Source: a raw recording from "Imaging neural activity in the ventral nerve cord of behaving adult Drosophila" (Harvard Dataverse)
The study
The authors open the dorsal thorax of adult flies so that nerve cord neurons and axons linking brain and nerve cord can be imaged by two-photon microscopy while the tethered fly moves its legs on an air-supported ball.

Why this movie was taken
It is one whole trial of many, collected to assess the functional properties of DNa01, a pair of descending neurons (split-GAL4 SS00731). Left: x-z cross-section of the neck connective, 0.104 µm/px horizontally; vertical is depth, scale unknown, and optics elongate spots. Cyan is GCaMP6s (calcium), red is tdTomato (activity-independent), white is both. Cyan rising relative to red reports calcium; shifts or changes shared by both suggest tissue motion, which is not corrected. Spots are not individually identified and may include other axons; the fly's left/right is unrecorded. Right: simultaneous infrared side view; yellow is a computed tint marking pixels that moved during that frame. It is black where video is missing (covers 0.7-235.5 s). 325 frames, 0.727 s apart, 0-235.5 s. Images are means of 2 scans, smoothed, fixed contrast. One behaviour snapshot per frame, so steps and walking direction are not resolved. No air puff detected; no control group.

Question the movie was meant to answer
Does calcium in the labelled axons change over the trial, do different axons change together or separately, and how does this relate to the fly's movements?

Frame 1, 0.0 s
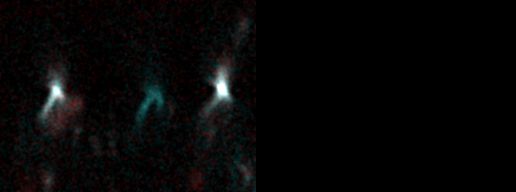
The system is a narrow relay between brain and legs. DNa01 is a pair of descending neurons, one per side, with cell bodies in the brain and axons running through the neck connective to leg circuits in the ventral nerve cord. Spikes travelling down each axon open voltage-gated calcium channels. GCaMP6s reports the calcium that enters, slowly enough to blur individual spikes into rises lasting a second or more, while tdTomato marks the same axons regardless of activity. In other work, DNa01 activity tracks steering during walking, with the two sides differing during turns, so this trial asks whether the axons rise together or separately, and when the fly moves.

Here the connective is cut across, and two strongly labelled axon profiles, widely separated, carry both markers; they are probably the DNa01 pair, though their identity is not established. Between them lies a weaker profile with GCaMP6s but almost no tdTomato. It may be another axon expressing little tdTomato; one frame cannot separate that from raised calcium. GCaMP6s is readily detectable in both outer axons, but without a baseline their brightness mostly reflects how much indicator they contain, so it does not show that they are firing. Behaviour video has not begun, so the fly's state is unknown.

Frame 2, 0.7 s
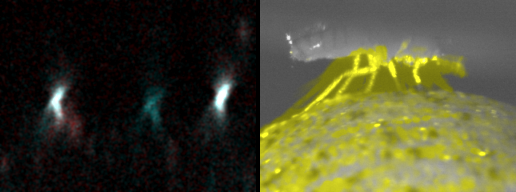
The fly is active as the behaviour record opens: its legs have swept through most of the space between body and ball, and the ball's surface pattern has moved too. The legs are therefore probably driving the ball, as in walking, but one snapshot cannot give direction or show when the movement began.

The axons show no clear calcium change to match. Both outer profiles alter their outline in GCaMP6s and tdTomato together, and the middle one also changes shape, which fits the connective shifting or deforming through the imaging plane. Leg and body movements probably tug on the nervous tissue, so brightness changes in one axon need checking against tdTomato.

The middle profile still carries GCaMP6s with almost no tdTomato. Its persistence fits an axon with little tdTomato, but 0.7 s is too short to exclude slowly decaying calcium. Because the fly is already moving, this is not a resting baseline.

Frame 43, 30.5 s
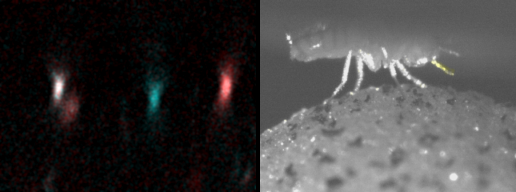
The two outer axons lose and regain calcium as the fly stops and restarts, falling together but sitting at different levels. Both are well loaded during vigorous movement up to 8.7 s. When legs and ball nearly halt at 9.4-10.9 s, GCaMP6s falls relative to tdTomato by about half on each side within 2 s; only the axon without a weak tdTomato-rich neighbour ends well below balance, because it starts lower. Both recover during movement, dip after a momentary halt at 21.1 s, and are reloaded by 26.2 s. That axon is still falling at 24.0 s when its partner is already rising. From 29.1 s the fly stands nearly still; by 30.5 s, with only one appendage moving, the same axon is lowest and its partner declines less.

Because tdTomato persists, tissue motion alone does not explain this. Spiking, and so calcium entry, probably falls at rest; in recordings from walking flies, DNa01 hyperpolarises when the fly briefly stops (PMC12279373). A steady difference in level could come from indicator content, but the different timing suggests some side-specific input; a link to turning is a guess.

In retrospect, the outer axons were probably calcium-elevated at the start. The middle profile stays GCaMP6s-rich even at rest, favouring an axon with little tdTomato over decaying calcium.

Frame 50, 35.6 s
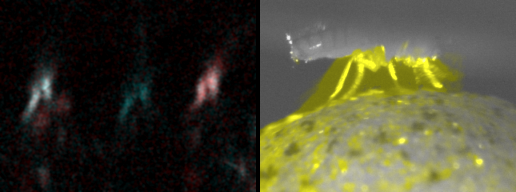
Both outer axons regain calcium as the fly bursts from near stillness into vigorous leg movement. At 31.3 s, with only one appendage moving, GCaMP6s is low relative to tdTomato in both, including the partner that had declined less. By 32.0 s the legs and ball are moving, yet the axons have barely changed. From 33.4 s GCaMP6s climbs relative to tdTomato in both, and by 35.6 s the partner is slightly GCaMP6s-rich while the other remains tdTomato-dominated.

This repeats the earlier pattern: probably a shared, movement-related rise in spiking, with the two sides differing in level. The lag does not show that the axons follow movement, because GCaMP6s rises slowly.

All three profiles split in two with matching offsets, so the connective probably jerked between the two averaged scans; no new axons appeared. The middle profile dims as it splits, and without tdTomato this cannot be separated from motion, but it shows no clear movement-linked rise.

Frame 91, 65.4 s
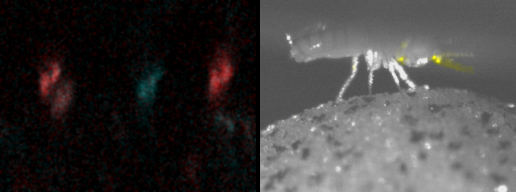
Both outer axons follow the fly's activity through two cycles of calcium rise and fall, which strengthens the case for a shared movement-related drive. During vigorous leg and ball movement at 40.7-45.8 s both are well loaded. The fly stands still at 49.4-50.2 s; GCaMP6s drops below tdTomato in both and is lowest at 50.9 s, just as the legs start again. Both reload with renewed movement by 55.2-60.3 s. From 61.8 s the ball is almost still again, and both axons drain steadily to a very low level by 65.4 s, although appendages near the head, probably forelegs, keep sweeping. The persisting tdTomato argues against motion alone, so spiking probably drops when the fly stops.

The two sides do not keep a fixed offset. The axon with the weak neighbour is clearly GCaMP6s-richer at 40.7-45.8 s, the pair is matched at 55.2 s, its partner is briefly ahead at 56.7 s, and the first axon leads again by 59.6 s. Unequal indicator expression alone would not readily explain this; a side-specific, perhaps turn-related, drive is a guess.

The weak neighbour stays tdTomato-dominated and the middle profile GCaMP6s-rich, neither clearly following movement, so the change is not a general colour shift. The crossed and doubled outlines are shared, fitting motion between averaged scans.

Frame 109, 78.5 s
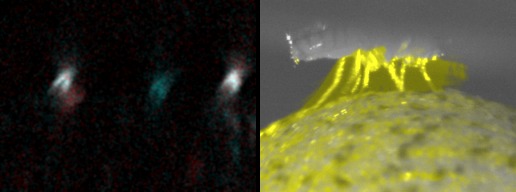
Both outer axons load with calcium again during a sustained bout of leg and ball movement, but on different time courses. At 67.6 s the legs are already sweeping while GCaMP6s remains low against tdTomato in both axons. By 69.8 s it has risen on both sides by similar amounts. Between 70.5 and 72.7 s the sides then move in opposite directions: the axon with the weak neighbour becomes GCaMP6s-rich while its partner falls back. The partner recovers to just below balance by 74.1 s, and at 78.5 s the two are nearly matched.

A shared drive probably switches on with movement, while side-specific input sets how strongly each axon fires from moment to moment. The opposite changes would fit a see-saw arrangement, proposed for the related steering neuron DNa02, in which inputs that excite one side inhibit the other (PMC12279373). Movement continues throughout the divergence apart from a brief slowing at 70.5 s, so its mere presence does not explain the difference. Changing turning drive would fit, but direction is unresolved.

The weak neighbour stays tdTomato-dominated and the middle profile GCaMP6s-rich, through the same shared splitting and stretching, so tissue motion alone does not explain the outer axons' rise.

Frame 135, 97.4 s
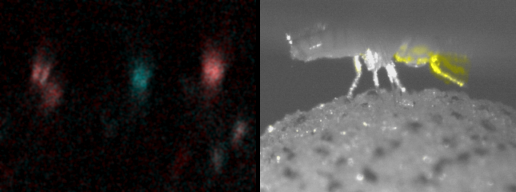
Both outer axons lose calcium when walking-like movement pauses, regain it when movement resumes, then lose it again, with the lead changing between them. At 81.4 s, during vigorous movement, the axon with the weak neighbour is GCaMP6s-rich and its partner near balance. The fly is motionless at 85.0-87.2 s, and both fall steadily from these unequal levels: at 85.0 s the first is near balance and its partner already tdTomato-dominated. Both are still low at 87.9 s, the first moment the legs sweep again, fitting slow indicator recovery after the pause or a delayed drive.

The order then reverses: the partner is modestly ahead at 90.9 s, but from 91.6 s it slips back while the axon with the weak neighbour becomes clearly GCaMP6s-richer by 92.3-94.5 s. A fixed difference in expression cannot produce that reversal, so side-specific input probably rides on the shared drive; turning remains a guess.

Movement wanes at 95.9 s, and by 97.4 s both are low while an appendage near the head sweeps over a still ball, as at 65.4 s. The drive therefore probably accompanies walking rather than any limb movement. The middle profile and weak neighbour keep their marker balance throughout.

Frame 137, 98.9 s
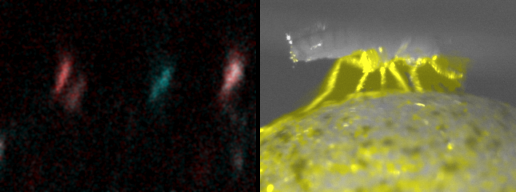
The outer axon without the weak neighbour begins reloading with calcium as the fly goes from near stillness into vigorous leg movement, while the other stays low. At 98.1 s the standing legs and the ball have only just shifted, and both axons remain tdTomato-dominated. By 98.9 s the legs are sweeping widely and the ball's surface is moving; GCaMP6s has risen against tdTomato in the core of the first axon, but hardly at all in the axon with the weak neighbour.

All the profiles are displaced and slanted together, so the connective has probably been pulled by the movement, but such a shared shift does not readily explain a marker change on one side only. The shared drive therefore probably returns with unequal strength or timing. Here the partner leads, whereas the axon with the weak neighbour pulled ahead after 69.8 s, so neither side leads every bout. This rests on one frame, and GCaMP6s is too slow to show whether spiking preceded movement. The middle profile and weak neighbour keep their marker balance.

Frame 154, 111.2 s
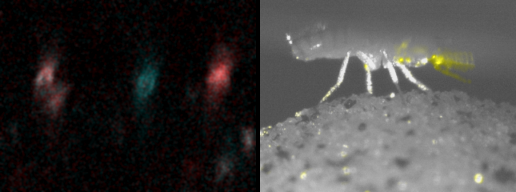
Both outer axons load with calcium once and then fall and partly reload through a run of brief stops, with the sides again diverging. The partner's lead at 98.9 s is brief: by 101.0 s, with legs and ball moving, GCaMP6s has risen strongly in both axons. The fly is motionless at 102.5-103.2 s, and both fall, the partner being lower. During a short burst of movement at 103.9-104.7 s the partner recovers slightly while the axon with the weak neighbour keeps falling, so their order swaps. A second halt at 105.4-106.1 s lowers both again. They are therefore still low at 106.8 s, as vigorous movement has only just restarted; slow indicator recovery probably explains this without any loss of drive during walking. By 109.0 s the axon with the weak neighbour is near balance, its partner less recovered.

From 110.5 s the ball is almost still, and at 111.2 s an appendage near the head, probably a foreleg, sweeps; the partner has fallen low again and the other retains some calcium, as at 85.0 s. Because they reach the pause from different levels, this probably reflects unequal recent firing, not necessarily firing at rest. The middle profile remains GCaMP6s-rich throughout.

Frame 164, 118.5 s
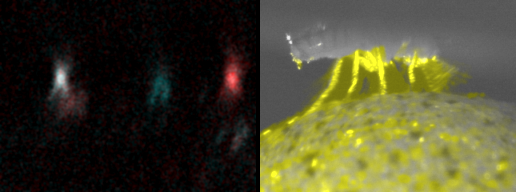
Calcium returns to one outer axon alone after both have emptied, the clearest separation of the two sides so far. During the pause, the calcium left in the axon with the weak neighbour drains away. By 112.7-114.8 s both axons are strongly tdTomato-dominated while the standing legs and ball stay still and one appendage sweeps near the head. This supports the view that the residue at 111.2 s came from recent firing, and that such sweeps do not engage the drive.

Legs and ball are moving by 116.3 s, yet both axons remain low through 117.0 s. By 118.5 s the axon with the weak neighbour has become GCaMP6s-rich while its partner has barely risen. Leftover calcium cannot explain this split, because both started low. The shared tissue shift does not readily explain it either, as the weak neighbour and middle profile keep their marker balance. Side-specific input, perhaps for turning, is probable; since the partner led at 98.9 s, the leading side varies between bouts.

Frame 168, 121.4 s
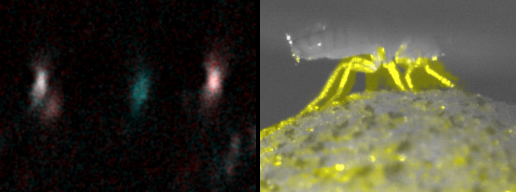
The lagging outer axon now takes up calcium too, turning the one-sided rise into a staggered activation of both axons. At 118.5 s it was still strongly tdTomato-dominated. By 119.2 s GCaMP6s has begun to climb in it, and by 119.9-121.4 s the two markers are nearly matched in its core, with tdTomato still slightly ahead. The axon with the weak neighbour gains no more over the same 3 s; it stays well loaded, with GCaMP6s at most slightly lower relative to tdTomato. The gap therefore closes mainly because the partner catches up, as at 78.5 s.

Legs and ball move throughout, so the onset of movement cannot time the partner's rise. A shared walking-related drive with side-specific strength or delay probably explains it; a change in turning is a guess. All profiles split together at 119.9 and 120.7 s, so the connective jerked between scans, but the middle profile and weak neighbour keep their marker balance, so motion alone does not readily explain the partner's gain.

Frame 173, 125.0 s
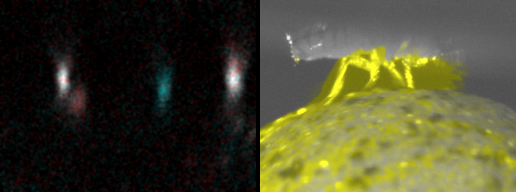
Both outer axons stay loaded with calcium through continued leg and ball movement, but they reach a similar level by different routes. The axon with the weak neighbour rises first: its GCaMP6s moves ahead of tdTomato at 122.8-123.6 s, then eases back to near balance by 124.3-125.0 s. Its partner is still slightly tdTomato-dominated at 122.8 s, approaches balance at 123.6 s, and the markers are about equal in its core by 124.3-125.0 s. The brief gap at 122.8 s therefore closes from both sides.

Probably a shared walking-related drive keeps both axons firing, while side-specific input briefly favours the axon with the weak neighbour and then fades; a change in turning drive would fit, but direction is unresolved. The connective moves strongly, doubling every profile at 123.6 and 124.3 s, yet the weak neighbour stays tdTomato-dominated and the middle profile GCaMP6s-rich, so motion alone does not readily explain the opposite changes in the outer pair.

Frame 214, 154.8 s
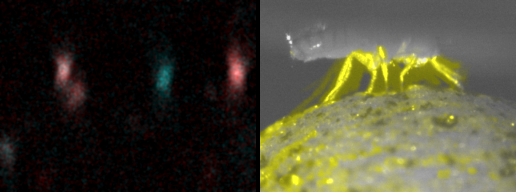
Both outer axons carry high calcium through a long active period, then drain when the fly stops. After a momentary halt at 127.2 s, GCaMP6s is slightly above balance in both at 130.1 s. A halt at 132.3-133.0 s lowers both, and at 135.2 s, with movement resumed, they split: the axon with the weak neighbour is already GCaMP6s-rich while its partner remains tdTomato-dominated. They are near balance at 139.6 s and both GCaMP6s-rich at 144.6-149.7 s, after more than 10 s of unbroken leg and ball movement, the longest such run so far in which both stay this high. The fly then stands almost still at 151.2-154.1 s, and both lose calcium steadily. At 154.8 s legs and ball have only just started again and both are still tdTomato-dominated, the partner more strongly.

The pair therefore probably shares a drive that is sustained during walking and lapses at stops, with side-specific input added at times; turning remains a guess. The low level at 154.8 s is probably left over from the pause, with GCaMP6s too slow to have recovered. The middle profile stays GCaMP6s-rich and the weak neighbour tdTomato-dominated, so a general marker shift is unlikely.

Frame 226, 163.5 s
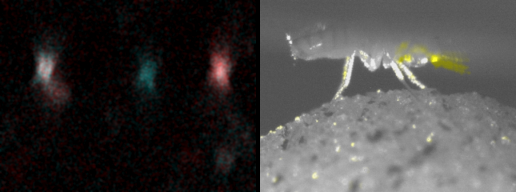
Both outer axons recover calcium during continued walking-like movement, swap the lead within this one bout, then lose calcium as the fly stops. At 156.3 s the axon with the weak neighbour is near balance while its partner is still strongly tdTomato-dominated. By 159.2 s this has reversed: the partner is near balance and the other axon is tdTomato-dominated. The axon with the weak neighbour then rises again, becoming clearly GCaMP6s-rich by 162.1 s, while its partner stays close to balance.

Legs and ball move throughout these swaps, so side-specific input probably varies within a bout, on top of the shared drive; alternating turns are a guess. By 163.5 s the standing legs and ball are nearly still, one appendage sweeps near the head, and the partner is already low while the other axon retains calcium, as at 85.0 and 111.2 s. Its higher level just beforehand supports residual calcium from recent firing.

The tdTomato-rich profile that comes and goes beside the middle one probably reflects tissue moving through the plane; the middle profile itself stays GCaMP6s-rich.

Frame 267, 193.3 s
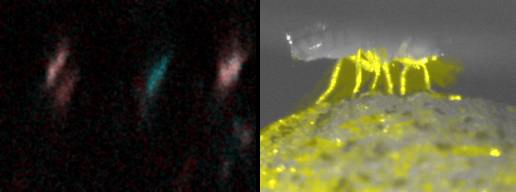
Both outer axons empty of calcium during a long pause, then reload one after the other, the widest separation of the two sides so far. The ball is still until 172.3 s, and both become strongly tdTomato-dominated although appendages near the head sweep until 168.6 s. A short burst of movement at 173.0-173.7 s raises the partner only; the fly then stands still again at 174.4-178.1 s and both fall. Movement resumes at 178.8 s. The partner reaches balance within 1.5 s and stays there, while the axon with the weak neighbour is still almost empty at 181.0 s and reaches near balance only by 183.9 s.

Then the order reverses during continued movement: from 183.9 to 187.5 s the axon with the weak neighbour becomes GCaMP6s-rich while its partner falls. Such opposite changes fit strong side-specific input, perhaps for turning. The ball stops at 188.3-190.4 s and both drain at similar rates, with time constants of about 2 s, so the calcium left in the axon with the weak neighbour probably reflects stronger recent firing rather than slower clearance. At 193.3 s, 2 s after movement restarts, both are still tdTomato-dominated. The middle profile and weak neighbour keep their marker balance, apart from another tdTomato-rich profile that moves into view beside the middle one.

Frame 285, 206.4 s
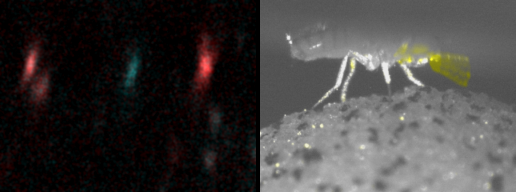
Both outer axons reload with calcium during vigorous movement, then empty together as the fly stops. Legs and ball move strongly at 194.1-201.3 s. The partner is briefly ahead at 194.1 s, but the axon with the weak neighbour approaches balance by 195.5 s, is clearly GCaMP6s-rich by 196.2-197.7 s and again at 202.1 s, as movement wanes; its partner stays slightly tdTomato-dominated. With the ball almost still at 204.2 s, the partner is already strongly tdTomato-dominated, the other only mildly. By 206.4 s both are strongly so, although an appendage still sweeps near the head.

The pair probably loses a shared walking-related drive, leaving GCaMP6s to decay from unequal levels. Both sides lose calcium at a similar proportional rate, so the higher axon again appears to hold more because it started higher, through stronger recent firing or more indicator relative to tdTomato, not because it clears calcium slowly. Its lead began well before the stop, so it is not purely a stopping signal. The middle profile and weak neighbour keep their marker balance.

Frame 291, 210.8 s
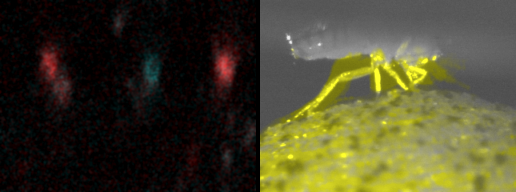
Both outer axons drain to very low calcium through the pause, and the first sign of recovery comes on one side as the fly starts moving again. From 206.4 to 209.3 s the ball and standing legs are still, and an appendage, probably a foreleg, sweeps near the head. Over that time the little GCaMP6s left in the axon cores fades further against tdTomato, so the last calcium is probably clearing with little new spiking. This again suggests that such sweeps do not engage the walking-related drive.

At 207.9 s every profile splits, yet neither outer axon gains GCaMP6s relative to tdTomato, so a jerk of the connective alone does not imitate the earlier rises.

Legs and ball are moving by 210.1 s and vigorously by 210.8 s, and both axons remain strongly tdTomato-dominated. The partner's GCaMP6s has nevertheless begun to climb, its level relative to tdTomato nearly doubling between 209.3 and 210.8 s, while the axon with the weak neighbour has hardly changed. The shared drive probably returns here with unequal strength or timing, as at 98.9 s, while slow GCaMP6s keeps the absolute level low, as at 32.0 and 67.6 s. The middle profile stays GCaMP6s-rich.

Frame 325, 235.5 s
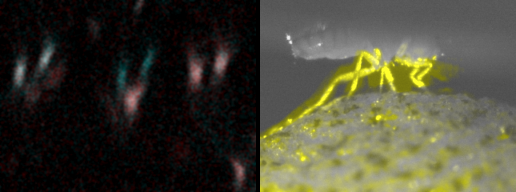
Both outer axons reload with calcium as vigorous movement continues, so the low levels at 210.8 s came before a rise, not a lasting loss of drive. The partner leads first, reaching its first crest at 212.2-213.0 s; then the sides move in opposite directions, and by 214.4 s the partner has fallen back while the axon with the weak neighbour is approaching balance. Both are near balance at 217.3-220.2 s. From 221.7 s the fly is motionless and both drain: at 223.1 s the axon with the weak neighbour is still near balance and its partner low, but by 225.3 s both are tdTomato-dominated. The retained calcium is therefore a brief remainder of recent firing.

Movement has resumed by 226.1 s, and both reload by 228.2-229.0 s. After a momentary slowing at 229.7 s they are nearly matched and lower at 231.1 s, then the axon with the weak neighbour pulls ahead and still leads at 235.5 s. Strong tissue motion doubles every profile there, but both copies of each outer axon keep the same marker balance, so the asymmetry is probably real.

Across the trial, the pair probably shares a walking-related drive with varying side-specific input; turning remains untested. The middle profile shows no matching marker change.

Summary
DNa01 neurons carry brain commands to leg circuits; spikes let calcium into their axons, which GCaMP6s reports slowly, while tdTomato marks the axons regardless of activity. Two outer axons, probably the DNa01 pair, carry both markers. In all 16 stops spanning at least two samples, calcium fell on both sides, with time constants of about 1.5-3 s, and it returned over the first few seconds of renewed leg and ball movement. Both were very low at the end of long pauses (65.4, 114.8, 171.5, 209.3 s) and highest after the longest unbroken movement (144.6-149.7 s). The sides also diverged: at 118.5 s only the axon with the weak neighbour had reloaded, at 180.3-181.0 s only its partner, and at times one rose while the other fell (70.5-72.7, 183.9-187.5, 212.2-214.4 s). A shared walking-related drive with varying side-specific input probably explains this. The middle profile and weak neighbour kept nearly the same marker balance, despite strong shared tissue motion.

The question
The movie answers it largely. Calcium clearly changes in both outer axons, mostly together: GCaMP6s relative to tdTomato varies more than fivefold and is strongly correlated between the sides (about 0.8). Ball movement, smoothed with a 3-4 s decay like that of a slow indicator, accounts for about three quarters of the variation in each outer axon, against about 15% in the weak neighbour and 4% in the middle profile. Both axons were clearly tdTomato-dominated during movement only within about the first 3-4 s after a stop. The rest of the variation includes separate and opposite changes on the two sides. The movie cannot show whether these track turning, whether spiking precedes movement, or whether the axons cause it. In recordings by others, DNa01 hyperpolarises when a fly briefly stops and its firing predicts steering (PMC12279373), which fits both parts. Axon identity is unproven, and this is one trial of one fly.

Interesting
First, the axon with the weak neighbour was GCaMP6s-richer than its partner in most of the trial, both moving and still, and so usually held more at stops (85.0, 111.2, 163.5, 188.3, 223.1 s). The two drained at similar rates, so slower clearance is unlikely. A fixed difference in indicator content probably contributes; two other flies of the same dataset also showed one axon steadily richer than the other. A preferred turning direction could add to it. Ball rotation and ratios normalised to each axon's own range would test this.

Second, forelegs, probably, swept near the head over a still ball while both axons kept draining (61.8-65.4, 110.5-114.8, 175.9-177.4, 206.4-209.3 s). The drive may be selective for walking rather than any leg movement. I am moderately sure; legs tracked frame by frame during grooming-like and walking bouts would test it.

Third, opposite changes during continued movement suggest that some input pushes the two sides apart. Other work proposes see-saw steering, in which inputs excite one side while inhibiting the other, for the related neuron DNa02 (PMC12279373). Whether that happens here is a guess; ball rotation compared with the left-right difference could decide.

